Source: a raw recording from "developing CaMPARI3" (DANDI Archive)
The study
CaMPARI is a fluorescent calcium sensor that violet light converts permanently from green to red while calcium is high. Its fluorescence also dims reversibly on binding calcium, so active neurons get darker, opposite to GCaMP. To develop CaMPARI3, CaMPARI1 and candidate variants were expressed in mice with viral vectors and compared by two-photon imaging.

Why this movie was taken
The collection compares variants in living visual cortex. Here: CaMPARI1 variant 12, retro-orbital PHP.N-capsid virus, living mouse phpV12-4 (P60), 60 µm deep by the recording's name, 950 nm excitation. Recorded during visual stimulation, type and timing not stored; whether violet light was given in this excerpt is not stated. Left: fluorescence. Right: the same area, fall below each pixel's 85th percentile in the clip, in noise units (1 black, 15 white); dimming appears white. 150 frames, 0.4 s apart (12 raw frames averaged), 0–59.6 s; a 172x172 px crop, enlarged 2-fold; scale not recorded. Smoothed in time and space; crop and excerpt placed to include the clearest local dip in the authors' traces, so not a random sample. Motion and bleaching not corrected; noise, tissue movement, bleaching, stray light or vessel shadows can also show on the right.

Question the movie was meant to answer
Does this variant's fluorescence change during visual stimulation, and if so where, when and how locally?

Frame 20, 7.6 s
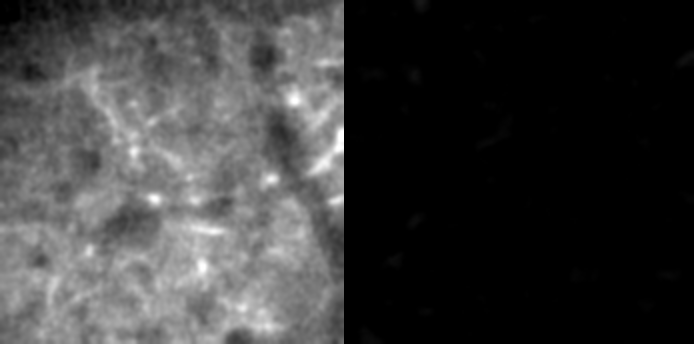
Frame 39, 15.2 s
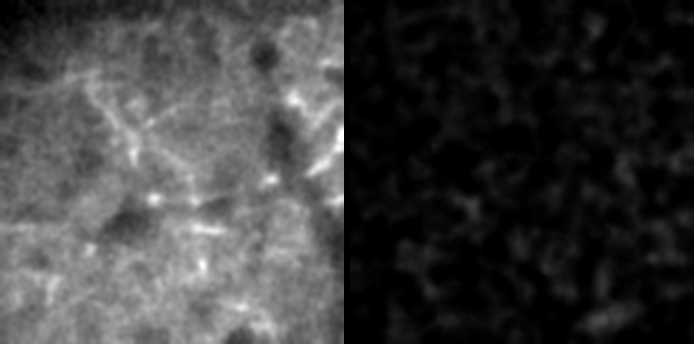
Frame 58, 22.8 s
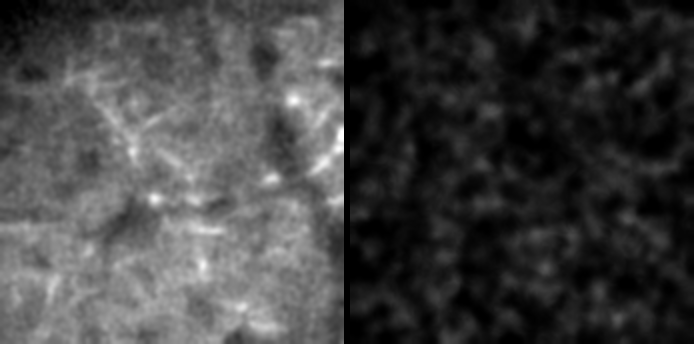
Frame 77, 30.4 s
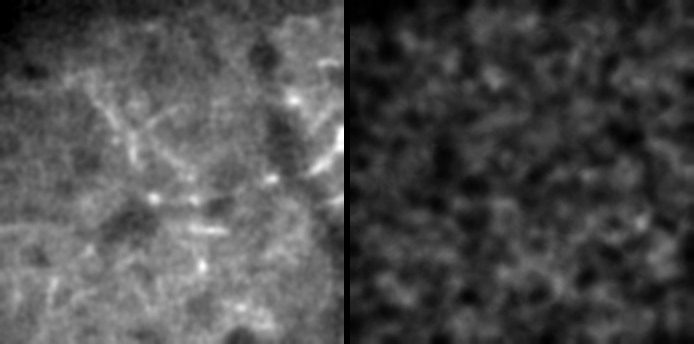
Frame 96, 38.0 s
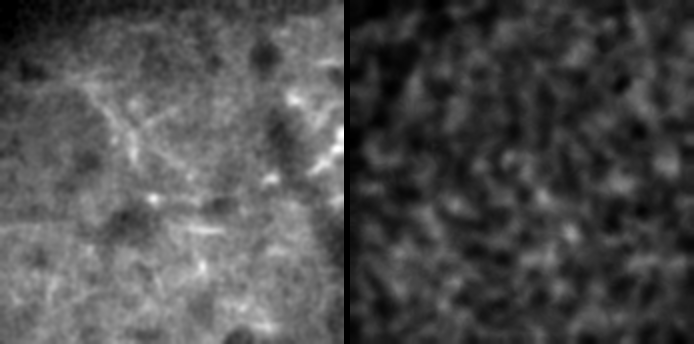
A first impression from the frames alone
Compact reversible dimming, broader than the process it covers. Seen: the drop map shows weak flanking patches at 25.2 s and one compact patch by 27.2 s, gone at 28.8 s; the notes measure about 8% at 26.4-26.8 s. It covers the process end and diffuse tissue, and the lower stem is spared. Established: this sensor dims reversibly on binding calcium. Inference: the patch is wider than the process, so the source may be a tangle of fibres from one or more neurons, a cell just out of focus, or a glial domain if glia express the sensor, rather than this dendrite. A brief local shadow or small axial shift is less likely but possible.

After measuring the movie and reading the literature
A forked patch of brain tissue briefly dims
In one recording from living mouse visual cortex, one irregular, fork-shaped patch about as wide as a nerve cell body dimmed by 6-10% for about two and a half seconds and recovered, perhaps because calcium rose in fine nerve branches, but what tissue dimmed and why could not be tested.

What cannot be tested here comes first: with no calcium-insensitive channel, z-stack, recorded promoter or stimulus times, neither calcium, nor the source, nor a link to vision is shown for this event.

CaMPARI darkens when it binds calcium. In this superficial field of mouse visual cortex, tissue at the upper end of a forked process darkens once (1 event in 1 recording). Between 24.4 and 27.6 s a region of about 430 px falls by 6.5% on average and 9.6% at its deepest spot, then recovers. It is 5.5 times the volume of the largest brightening, used as a noise control. Shifts are at most 0.14 px, and motion and blur predict 0.15% of brightness, against the 7.3% seen.

The excerpt was chosen for its dip, so its occurrence says nothing about frequency. Averaging 12 raw frames and smoothing lengthen and round the event, but smoothing of noise did not produce a comparable cluster. Bleaching is slow and does not recover.

The outline is irregular: two limbs meet beside the process end, filling 57% of the convex hull, against 80-95% for the main events in four other movies. None of 450 injected round dips was as irregular. Against this, the fork depends on threshold (0.67 at 2.5 SD, 0.85 at 3.5 SD) and fades with smoothing. Dips on bright cell bodies occur in 3 of 5 other movies, a branched patch in 0 of 5, and 1 of 5 shows no dip above control.

The best reading is calcium rising in a small branched neuronal arbor (inference, about 60%). A related study used a PHP.N vector with a neuronal promoter, but the promoter here is unrecorded. A defocused or asymmetric cell, a glial domain and a vessel effect remain possible. Weak brightening elsewhere coincides and sharpness falls by 2 SD, mostly after the dip's peak; but no dark fork underlies the patch and the brightening pattern does not recur or track it.

Two additions failed. Limb-before-junction order lies within noise. The dip does not follow the bright process beyond chance, and the stem does not dim, so it cannot be assigned to that dendrite.

No paper is linked, and searches found no CaMPARI3 paper. The nearest opened, PMC9871923, records CaMPARI dimming of segmented cells in V1 at 950 nm. Branch-specific tuft events are known but rare with GCaMP6, under 3%. What is left is one isolated neuropil patch seen with this variant: an ordinary type of event in a compartment not covered by the passages read.

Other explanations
Out-of-focus cell body, or a cell body with an active process, about 14%. For: area (434 px) is like the soma in rec_15978855 (407 px); smoothing makes the patch compact (solidity up to 0.87). Against: 0 of 450 injected round dips were as irregular, but an asymmetric cell was not simulated.
Astrocyte or other glial domain, about 12%. For: patchy and seconds long; an opened paper discusses V1 astrocyte domains about 10 um across. Against: neuronal promoter likely but unrecorded; another paper gives microdomains as under 5 um and under 2 s, smaller than this patch if the scale is about 0.6 um/px, itself an assumption borrowed from a check.
Vessel shadow or dilation, about 9%. For: a forked shape could be a vessel; structures at rows 72 and 104 brighten by about 4% at the same time. Against: no dark forked vessel under the footprint; nearby dark profiles do not follow its time course. Not excluded.
Axial movement, about 4%. For: sharpness drops about 2 SD, mostly at 27.6-28.0 s after the dip's peak; weak brightening elsewhere. Against: no lateral shift; the brightening pattern does not recur outside the event (largest projection 0.19) or track the patch (r=0.08).
Noise, about 1%: the cluster is 5.5 times the largest control.

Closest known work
Nearest: PMC9871923 (opened by passages): states that CaMPARI dims with calcium and records it dynamically in mouse V1 at 950 nm, 30 frames/s, 512x512 px, about 300 um field. Same: sensor family, region, wavelength, sign. Differs: the passages read concern segmented cells and grating responses. What is left as new: one isolated irregular patch in superficial neuropil with a CaMPARI1 variant.
PMC6202339 (opened by passages): CaMPARI2 in V1 with conventional calcium recording of cell bodies; neuropil is subtracted.
PMC10570384 (opened by passages): AAV-PHP.N-SYN1-flex-CaMPARI2; photoconversion, not dimming.
PMC6974354 (opened by passages): V1 layer 5 tuft calcium with GCaMP6; branch-specific transients under 3%. Same: superficial dendritic calcium. Differs: identified branches, opposite-sign sensor.
PMC4632942 (opened by passages) and PMC5524333 (opened by passages): astrocyte domains; different cell type and sensor.
PMC5519560 (opened by passages): V1 neuropil activity coherent over at least 200 um; this patch is isolated.

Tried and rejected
In-plane motion and blur as cause: rejected. Limb-first travel: plausible in maps, but within the null range and lags straddle zero; a second singular component slightly exceeds the null maximum (1.02 against 0.96), suggestive only. Fork as a noisy round dip: 0 of 450 injected dips were as irregular, yet the fork is not stable across thresholds, so it is kept only as an irregular outline. Dimming tied to the bright process: raw correlation -0.37, within noise once coarse position is removed and an independent structure image is used. Repeat at 35.2-35.6 s: edge of the null. Concurrent brightening at rows 72 and 104: clusters of 241-243 voxels against 191 for another in the same clip, not claimed. Global neuropil response: annulus changes by only -0.5%.

